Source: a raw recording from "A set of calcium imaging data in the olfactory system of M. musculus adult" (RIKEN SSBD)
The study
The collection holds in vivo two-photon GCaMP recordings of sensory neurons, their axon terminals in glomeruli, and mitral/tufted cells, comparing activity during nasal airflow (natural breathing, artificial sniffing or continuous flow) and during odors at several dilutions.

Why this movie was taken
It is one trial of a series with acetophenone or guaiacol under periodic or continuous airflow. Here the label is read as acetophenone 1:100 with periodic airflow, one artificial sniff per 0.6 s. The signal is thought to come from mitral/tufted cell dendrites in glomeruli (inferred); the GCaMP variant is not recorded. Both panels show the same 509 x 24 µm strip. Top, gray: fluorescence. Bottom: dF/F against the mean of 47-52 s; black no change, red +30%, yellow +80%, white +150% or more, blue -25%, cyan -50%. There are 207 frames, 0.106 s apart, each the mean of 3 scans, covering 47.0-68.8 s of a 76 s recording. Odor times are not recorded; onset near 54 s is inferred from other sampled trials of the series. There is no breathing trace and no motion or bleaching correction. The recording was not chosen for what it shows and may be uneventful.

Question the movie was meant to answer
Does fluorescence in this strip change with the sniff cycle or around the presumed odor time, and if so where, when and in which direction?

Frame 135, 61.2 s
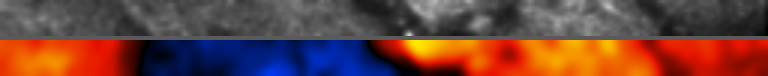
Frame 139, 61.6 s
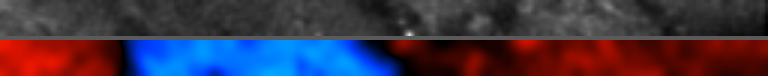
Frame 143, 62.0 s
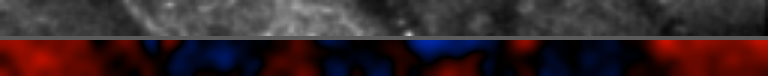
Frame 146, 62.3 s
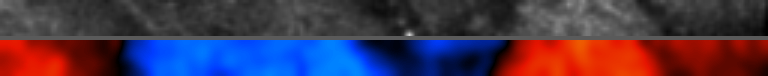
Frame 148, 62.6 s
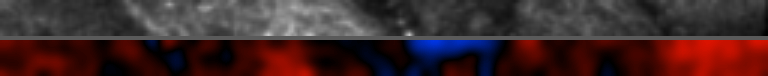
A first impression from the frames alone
One glomerulus drops an airflow pulse after presumed odor while its neighbour keeps cycling. Seen (notes): after 95% pulses until 60.8 s, calcium fails to rise near 61.4 s, sinks to 35-40% below its mean, rises only to its mean at 62.0 s, and regains a pulse of about 20% at 62.7 s. The fainter neuropil keeps its timing throughout, so a skipped sniff is unlikely. Inference: a brief, glomerulus-specific loss of airflow drive follows odor. Receptor adaptation that removes the mechanical response too, presynaptic GABA-B inhibition and interneuron inhibition all fit. The minimum deeper than any pre-odor trough may be only clearance prolonged by the missed input, so it does not prove active inhibition.

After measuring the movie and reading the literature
Glomerulus misses one clean-air pulse after odor ends
In four of four trials, when a run of ten odor pulses stopped, one strongly excited spot in a mouse's smell centre did not respond to the next puff of clean air, while a spot beside it kept following the puffs.

What cannot be tested comes first: there is no valve or flow trace, no image of sensory terminals, no drug, and one field from presumably one animal. Cause and site stay open.

The observation holds. The bright glomerulus follows every puff of clean air before odor and gives ten large pulses during it. At the next puff it does not rise at all: 4 of 4 periodic trials, against 0 of 44 pre-odor cycles, whose smallest rise is 0.43. The neighbour G3 still pulses in 4 of 4, so the puff arrived, although in movie 148 its pulse is below its pre-odor range (0.33; minimum 0.44).

The timing needs correcting. All six movies have ten odor pulses and the silence follows the tenth. In the main movie odor starts one cycle later than in its replicate and so does the missed pulse. This is an odor-offset effect.

The reader asked whether the deep minimum is only calcium clearing for longer. In 2 of 2 continuous-airflow trials there is no pulse to miss, yet the glomerulus falls to about half of a steady baseline. Nor does a fluorescence floor explain it: after acetophenone the next pulse starts from that floor at full size (2 of 2). After guaiacol the second pulse is still about a third of normal (2 of 2). A small first pulse hidden on the falling signal cannot be excluded.

'One glomerulus' is too narrow. G2 also shows no first pulse in 4 of 4, though its pulses are small, and L is reduced in 3 of 4. A simple rule that more excitation gives more loss is not established: the correlation over regions is -0.68, but -0.47 (p 0.07) without G1, and L loses more after the odor that excites it less.

Could processing have produced it? Averaging three scans gives 0.106 s frames, about six per cycle, enough to show all 44 earlier pulses. The strip is a single plane, so focus is not measured directly, but the immobile spot and tissue position hold in the main movie, and the effect recurs at odor end. Excerpting starts at 47 s and does not touch the event. Display scaling changes percentages, not the absence of a rise.

Offset suppression of odor-excited glomeruli is known in mouse M/T imaging (PMC13066794). What remains is the cancelled clean-air pulse, a new case of that kind. The probable source, Iwata et al. 2017, could not be read and may plot it.

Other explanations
(a) Skipped or weak sniff: G3 keeps pulsing in 4 of 4, and the dip occurs without sniffs in 2 of 2; under 3%. A partial flow disturbance from the valve at odor end is not excluded without a trace, and the reduced G3 and R pulses in movie 148 (1 of 4) would fit it; about 7%.
(b) Motion, focus, saturation, splicing: bounded shift 0 to -1 enlarged px, immobile spot 0.368 against 0.364 +/- 0.021 in the main movie, saturation at most 3% of G1 pixels there; under 2%.
(c) Calcium clearance or indicator floor alone: explains the smooth decay, and the absolute minima are alike in 5 of 6 movies (0.120-0.127; 0.16 in 145), so the depth of silence is not measured. But a full-size pulse rises from that minimum one cycle later in 2 of 2 acetophenone trials. A small first pulse could still be hidden on the falling signal. Under 5% as sole cause.
(d) Sensory-neuron adaptation or afterhyperpolarisation through a shared odor and mechanical cascade: fits; untested.
(e) Presynaptic GABA-B, interneuron inhibition or intrinsic M/T adaptation: fits; untested.
(f) Inhibition from another glomerulus at offset: R's mean stays high after acetophenone, so a late-active neighbour exists; not excluded, but guaiacol gives the loss without it.

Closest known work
Nearest, opened in passages: PMC13066794 (iScience 2026). Thy1-GCaMP6f imaging of M/T dendrites in mouse glomeruli, acetophenone among the odors; glomeruli responding during odor are suppressed after it ends. Same: offset suppression of odor-driven glomeruli. Left as new here: under artificial sniffing, the first clean-air pulse is absent in a glomerulus whose neighbour still pulses.
Opened in passages: PMC8059884 (M/T calcium suppression nearly always accompanied by suppressed glutamate input, during odor, not a later clean-air pulse); PMC13116878 (airflow drives basal glomerular activity, cites Iwata 2017); PMC3027679 (airflow-locked M/T firing in rats); PMC7378796 (sniff-locking in GCaMP); PMC4672005 and PMC6397952 (adaptation and concentration change across sniffs). None reports the missed clean-air pulse in the passages read.
Not openable: Patterson 2013, PMC3761593; Connelly 2015, PMC4299258.

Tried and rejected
Unbounded phase correlation gave spurious shifts of about 266 px in movies 147, 148 and 151; replaced by bounded high-pass registration. Local sine amplitude gave 6-9 for the missed cycle because decay curvature leaks in; the trough-to-peak rise, 0.00 in 4 of 4, replaces it. Dropped: 'spared regions are those less excited by odor' (R after acetophenone and L against guaiacol contradict it), 'G1 is the most excited region' (G2 is larger on average with acetophenone, 0.97-1.04 against 0.76-0.77), and 'loss scales with own response' as a claim. Percentages depend on unknown display black level and detector offset; counts do not. Pre-odor phase was compared in full only in the main movie and printed windows.

